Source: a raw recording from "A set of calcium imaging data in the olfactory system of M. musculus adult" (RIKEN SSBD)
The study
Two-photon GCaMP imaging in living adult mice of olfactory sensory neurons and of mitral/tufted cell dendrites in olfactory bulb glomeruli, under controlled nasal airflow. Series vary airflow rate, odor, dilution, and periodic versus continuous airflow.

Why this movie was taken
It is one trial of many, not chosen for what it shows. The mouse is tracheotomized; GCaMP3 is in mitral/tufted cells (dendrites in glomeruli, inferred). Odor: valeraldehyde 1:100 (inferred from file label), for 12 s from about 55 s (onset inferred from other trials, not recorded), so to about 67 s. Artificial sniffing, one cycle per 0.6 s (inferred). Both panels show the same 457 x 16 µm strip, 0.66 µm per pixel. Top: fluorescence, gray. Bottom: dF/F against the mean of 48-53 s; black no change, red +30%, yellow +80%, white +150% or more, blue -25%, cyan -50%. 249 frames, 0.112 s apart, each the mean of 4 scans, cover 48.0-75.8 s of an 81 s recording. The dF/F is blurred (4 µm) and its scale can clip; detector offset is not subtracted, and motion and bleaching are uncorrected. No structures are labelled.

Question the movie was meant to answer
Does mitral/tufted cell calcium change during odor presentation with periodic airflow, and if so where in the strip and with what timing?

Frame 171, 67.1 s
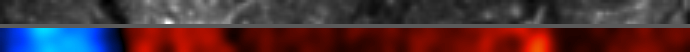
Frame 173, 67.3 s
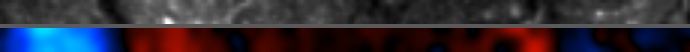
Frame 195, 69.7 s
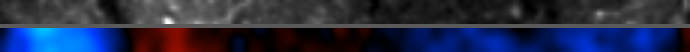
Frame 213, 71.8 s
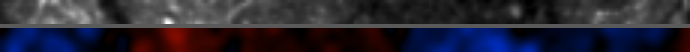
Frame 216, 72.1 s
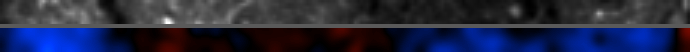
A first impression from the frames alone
A glomerulus-sized territory undriven by the odor fires at odor offset and then once per sniff. Seen: this neuropil averages 0 to -4% during odor, then rises to about +20% at 67.1 s as the driven territories collapse. It crests again at 67.7, 68.3, 68.9 and 69.5 s on a raised level and weakens over seconds. Its pulses are about twice the pre-odor size. Inference: release from lateral inhibition, unmasked airflow drive, a lasting flow or pressure change at valve switching, or recruitment by falling odor. Simple recruitment at low concentration is weakened because no comparable response appeared as odor arrived, although onset may have been too steep. Inhibition would have to gate sniff input without much lowering resting calcium, since calcium barely fell during odor.

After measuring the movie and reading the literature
A silent glomerulus brightens when the odor stops
In one recording of a mouse's smell center, a patch about 60 µm long that an odor had not excited lit up within about one sniff of the odor ending, then pulsed with each sniff about twice as strongly as before and faded over seconds.

The cause is untested: no blank valve trial, repeat, flow trace or sensory axon recording is available, and this is one trial in one mouse.

What is seen is firm. A zone about 60 µm long beside the dark gap is not excited by 12 s of valeraldehyde. Before odor it pulses weakly at the sniff rate. During odor its mean is slightly lower (-1.7 against 0.2%) and its pulses smaller. In the first sniff in which the driven zones collapse, at 67.0 s, it jumps to about 20%, and it crests at 18-23% in the next four sniffs. In 15 of 15 cycles to the end of the excerpt, its mean and crest exceed every one of 10 pre-odor cycles; its pulse does so in 10 of 15. The pulse is about double (3.3 to 7.2), or 1.6 to 1.8 times if divided by current brightness. Lateral movement, repeated frames and saturation do not explain it, and averaging or blurring could not make a step confined to one zone.

It is not the only zone raised afterwards. A sliver at the right edge of the strip is also raised in 11 of 15 cycles. That sliver had been excited by odor. This counts against a story in which prior suppression is required, and for a shared cause such as residual odor or changed flow.

The favoured account, at 40%, remains release from mild suppression with an overshoot. The smaller mean and pulses during odor support it. Against it, the suppression is slight, light from the neighbour may contaminate the odor-period pulses, and plain unmasking would not double them. Residual or falling odor is a close rival (33%): the tuft's slow recovery fits it, but one weak sniff at odor arrival excited the most sensitive zone and not this one. A flow change (14%) is weakened by smaller pulses in W and Z and by the tuft's return to its old pulse size, though those zones carry after-effects of the odor. Relief of the sensory neurons themselves cannot be separated here.

OFF responses are known. The nearest paper opened, PMC3578271, found 2% of responding glomerular regions OFF, and rebound in 4 of 7 odor-inhibited neurons. Mitral cells also show occasional off-responses (PMC4219419). What is left as new in the passages I read is only the form: enlarged pulses on successive clean sniffs, for seconds, under artificial sniffing. The probable source paper, Iwata 2017, could not be opened, so it may already plot this. I score it as a clear new case of a known kind.

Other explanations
1. Falling or residual odor, a wash-out contaminant, or an odor that suppresses at full strength and excites when dilute (about 33%). FOR: the tuft stays near -37% until about 68.2 s, starts to recover by 68.8 s and reaches 0 near 75 s while X falls from 15 to 5-7%; the odor-excited edge sliver is also raised, strongest near 69 s. AGAINST: the one weak onset sniff lifted Z to 17.0 (pre maximum 7.9) but X only to 4.1 (pre maximum 6.2); X is still raised after the tuft recovers. n=1 sniff, and adaptation differs, so exclusion is weak.
2. Lasting flow or pressure change at valve switching (about 14%). FOR: a second zone, the edge sliver, is raised, with pulses 10.2 to 14.0 in the first five cycles; Y's pulses rise slightly (5.8 to 7.3), and its mean exceeds its pre-odor maximum in 5 of 15 cycles. Phase in Y and W is also later after odor, though a small period error would do this. AGAINST: lock-in pulses in W (6.7 to 3.8) and Z (2.8 to 0.4) shrink and the recovered tuft returns to 7.3 from 8.3. These zones carry odor after-effects and are imperfect controls.
3. Relief of sensory neurons from direct odor inhibition (about 10%). Fits the same trace; needs axon imaging.
4. Motion, display, bleaching or leaked light (about 3%). Sharp borders, small shifts, and no adjacent source rising then. Axial movement is not measurable.

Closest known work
Nearest: PMC3578271 (passages read; figures not seen), Homma 2013, mouse bulb two-photon calcium imaging. OFF responses follow odor end across stimulus lengths; of 91 responding glomerular regions 87% ON, 11% inhibited, 2% OFF; 4 of 7 odor-inhibited neurons rebounded above prior rate. Same: OFF response in a glomerular region, rebound at odor end. Differs: synthetic dyes, mostly juxtaglomerular cells, 2 s odor. Left as new: enlarged sniff-locked pulses for seconds, in mitral/tufted signal under artificial sniffing, in one trial.
PMC4219419 (passages read): mitral cells occasionally show off-responses (citing Davison and Katz 2007; Kato 2012); none in almost 1000 external tufted cell-odor pairs. Single cells, no controlled sniff pulses.
PMC6397952 (passages read): some mitral/tufted cells respond to concentration decrements; adaptation or circuit causes suggested. Spikes, concentration changes between sniffs.
PMC3610170 (passages read): mitral/tufted glomerular GCaMP2; sniff bursts at offset can look like responses. Here the rate stays near 1.67 Hz, but flow size is unrecorded.
PMC8127944 (passages read) allows for post-inhibitory rebound in tufted cells. PMC8059884 and PMC6597857 (passages read): varied input and output dynamics and suppression; no offset overshoot in the passages read.
PMC11908152 (word search only): no match.

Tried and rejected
In-plane motion, duplicated frames, saturation. Leaked light as the cause of the offset rise: Y is falling and the tuft flat and dark then; leakage into X during odor cannot be excluded. Faster sniffing: fitted period stays near 0.6 s. A phase delay of X (51 to 104 ms) was set aside because W and Y move similarly. Gray-panel percentages were not used for size because the black level inflates them.
Processing: the movie averages 4 scans per frame (0.112 s, about 5 frames per sniff), blurs dF/F by 4 µm and omits the detector offset. These can blunt or rescale pulses and soften borders but cannot create a step at one time in one zone. X's dF/F is inside the unclipped range. The excerpt ends at 75.8 s, so full recovery is unseen, and the strip edge cuts the second raised zone.
My earlier statement that no other zone was raised after offset was wrong and is withdrawn.

